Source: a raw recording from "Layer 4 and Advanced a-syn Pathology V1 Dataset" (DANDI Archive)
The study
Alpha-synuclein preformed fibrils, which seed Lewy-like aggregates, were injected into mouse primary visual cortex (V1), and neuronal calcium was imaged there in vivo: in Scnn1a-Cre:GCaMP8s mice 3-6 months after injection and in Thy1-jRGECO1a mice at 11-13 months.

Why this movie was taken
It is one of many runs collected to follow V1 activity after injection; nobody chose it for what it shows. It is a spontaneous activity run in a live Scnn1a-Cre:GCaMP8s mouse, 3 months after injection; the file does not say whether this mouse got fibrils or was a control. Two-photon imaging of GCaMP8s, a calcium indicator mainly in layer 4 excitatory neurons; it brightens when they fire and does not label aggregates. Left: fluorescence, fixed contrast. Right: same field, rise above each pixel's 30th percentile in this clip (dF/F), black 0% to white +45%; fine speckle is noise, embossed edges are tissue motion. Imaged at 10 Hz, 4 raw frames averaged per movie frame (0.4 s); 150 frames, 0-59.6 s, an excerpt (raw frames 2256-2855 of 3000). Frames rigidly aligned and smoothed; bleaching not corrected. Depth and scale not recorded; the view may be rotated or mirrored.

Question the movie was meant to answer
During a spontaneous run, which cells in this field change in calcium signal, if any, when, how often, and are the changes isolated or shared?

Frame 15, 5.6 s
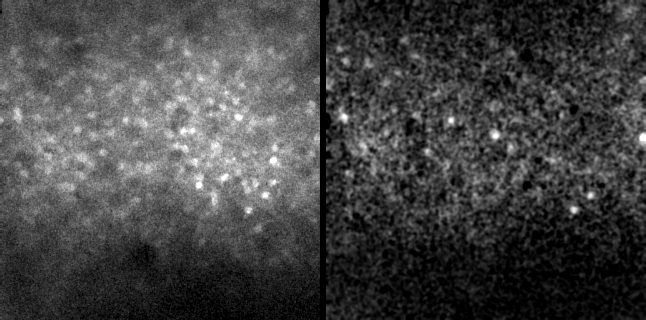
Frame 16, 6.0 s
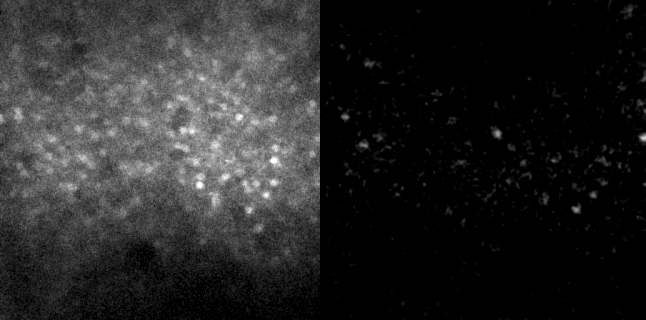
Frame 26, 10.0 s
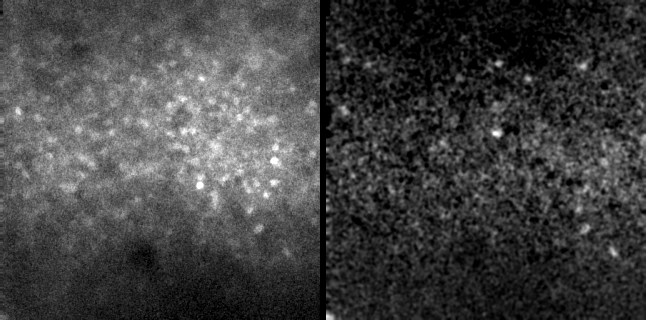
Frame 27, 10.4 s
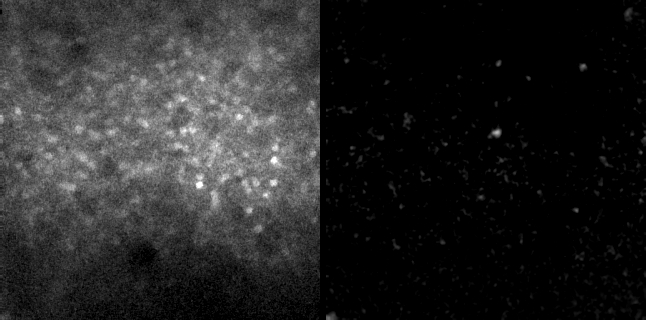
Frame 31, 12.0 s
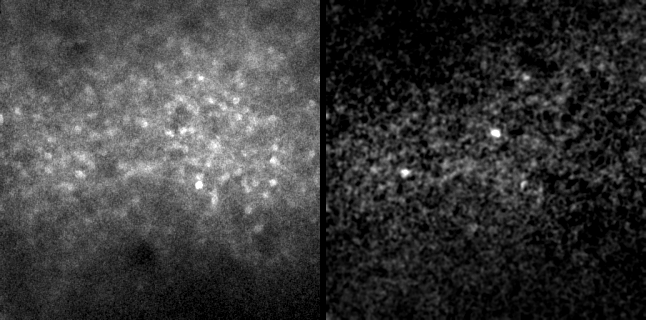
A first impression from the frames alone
Soma-sized dark discs during the diffuse rises fall on identified neurons that are active at other times. Seen: while the surrounding tissue is raised at 5.6 s, the close-up shows compact near-black discs at about the positions of the upper-right cell, the lower neuron and one cell between it and the centre. At 10.0 s similar discs lie at about the companion soma and the second central-pair cell. The notes do not mention them. Inference: if the diffuse rise came from excitation or detector gain, it should lift these pixels in proportion, so the discs argue against a purely multiplicative cause. Two biological readings remain: haze from neuropil or out-of-focus cells adds less in proportion to a bright soma, or these neurons are really less active while their neuropil is driven, for example through inhibition. Simple dilution should still leave a small rise, so near-zero values deserve a check. Noise, small misregistration, or a 30th-percentile baseline raised by the cell's own activity could also produce dips.

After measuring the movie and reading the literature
Dark neuron spots: raised baseline plus noise
When the whole picture briefly brightens, a few neurons look black in the change map, but at the two moments in question every one of the 15 that could be measured cleanly was in fact brightening; they look black because their reference level was set too high for that moment and the measurement is noisy.

The first reader saw bright neurons become black discs while the tissue around them glowed, and asked whether they were silenced as their neuropil was driven. The discs are real in the displayed change map: at 5.6 s and 10.0 s several bright somata show 0-1% against 10-13% around them. They are few: 5 of 179 and 10 of 146 measurable somata.

They are not shown to be quiet. In fluorescence recovered from the left panel, all 15 of those dark somata were below their own reference before and after the rise, and all 15 brightened. The upper-right cell goes from 284 to 295 with a reference of 323; one at 10.0 s goes from 301 to 324 against 342. The reference is the 30th percentile of this one-minute excerpt, and these cells are brighter at its start and after about 15 s. The excerpt and percentile therefore help to produce the discs, and a display that floors at zero turns a small rise into black. Using a sliding reference leaves none and one.

The baseline is not the whole story. It explains about half of the shortfall at 5.6 s and a quarter at 10.0 s; the remainder is a rise smaller than the surround's. That remainder does not recur in the same cells (rank correlation 0.02), as noise would predict. Dilution by additive haze may contribute: bright somata rise less than pure gain predicts at seven of seven unsmeared rises. Blur could do this as well, so the mechanism of the diffuse rise remains untested.

Two results at first spoke against this reading. At 3.6 s (frame 10), 20 of 193 somata fall in absolute terms. That frame is smeared by motion, with contrast down to 0.70, which the frames at 5.6 and 10.0 s do not share. It also supplies most of the pooled dark cases, so pooled enrichment figures say little about the two named frames. The second is the lower bright neuron at 5.6 s: it shows no rise, but it is clipped in the display and the sign depends on where the mask is placed. A few falls at frame 34 are unexplained.

Injected suppression would have been found in 72% of cells, so widespread silencing is unlikely; a rare weak case is not excluded. All five other movies show a small excess of dark somata, with the baseline signature in three; motion was not checked there.

The reader listed a raised baseline and noise as possible causes, and those fit best. The inference against a multiplicative cause does not follow from the discs. The nearest opened work is PMC5823956, on additive neuropil and processing-made negative transients. No source paper was found, and the injection status is unknown, so nothing here bears on fibril pathology.

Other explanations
1. Suppression of these neurons while neuropil is driven: about 3%. For: (202,184) at frame 15 changes by -5.6 units in its 19 of 29 unclipped pixels while its ring rises 32 (residual sd 19). Against: 0 of 217 somata fall versus adjacent frames at frames 15 or 26 counting the 15 mm-free simple way is limited by clipping for 24 cells, so the clean count is 0 of 193; smaller rises do not repeat (rho 0.02); injected suppression equal to the ring rise would be detected at z<-2 in 72% of cells versus 1.3% of uninjected ones. A no-suppression simulation gives 73-124 dark cases against 75 seen, but it counts noise twice. Full-mask values for (202,184) gave -4.9; the nearest automatically detected soma centre is (199,185), which gave +26, so even its sign depends on mask placement.
2. Additive haze alone: a contributor, insufficient by itself for near-zero. Bright somata rise between additive and pure-gain predictions: at the seven rises other than frame 10, k = 0.25-0.92 (0 additive, 1 gain). The pooled 0.34 includes the smeared frame 10 (k = -1.52) and is biased low.
3. Pure gain or flicker: mildly disfavoured by k<1 at all 7, but blur would also lower k; the discs themselves do not decide it. A mixture is not excluded.
4. Motion: the cause at frame 10, where image contrast falls to 0.70 and cells are visibly smeared; 20 of 193 unclipped somata fall there. Not at frame 15, where contrast is 1.02, or frame 26, 0.995 against 0.89 and 0.94 before and after.
5. Noise alone: residual sd 10-15 units against ring rises of 32-47. Selects which cells go dark, but does not explain the soma enrichment or baseline offset.

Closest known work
Nearest: PMC5823956 (FISSA; opened). It treats soma signal as a linear additive mix with neuropil, notes that subtraction can create false negative transients, and uses a 5th-percentile F0. Same: additive neuropil and processing-made negatives. Differs: there the negatives come from subtraction, here from a high whole-clip percentile. Nothing biological is left as new.
PMC5519560 (opened): neuropil in mouse V1 is locally uniform, contaminates somata (scale about 0.6), and slow drift is high-pass filtered. Differs: layer 2/3, gratings; no dark discs in the passages read.
PMC8643497 (opened): a-synuclein cortex imaging with neuropil correction and sliding 8th-percentile baseline; striatal seeding.
PMC5955878 (opened): V1 somatic suppression in absence seizures, but neuropil falls too, unlike here.

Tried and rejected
Left-panel dF/F at frame 39 suggested darker discs at (199,185) and (273,161). For the first this is display clipping (right-panel dF/F 39.5%); clipped somata were excluded from clean counts. Two cells lagging at 9 of 12 rises in a check were set aside, since one of the positions near there is clipped; the other was not identified. Absolute falls at frame 10 (31/217 in all, 20/193 unclipped) looked like suppression and were traced to motion smear. At frames 34, 39 and 48, 11, 8 and 13 of 193 also fall; these rises are smaller, control masks show falls too at frames 39 and 48 (0.06 and 0.10) but not at 34 (0.05 soma vs 0.01 control), which was not explained. The extreme negative tail at rises (0.58% below z -3 versus 0.16% elsewhere) accompanies a larger positive tail (0.88 vs 0.26%), so it is broadening. Counts come from inverting the 8-bit display.

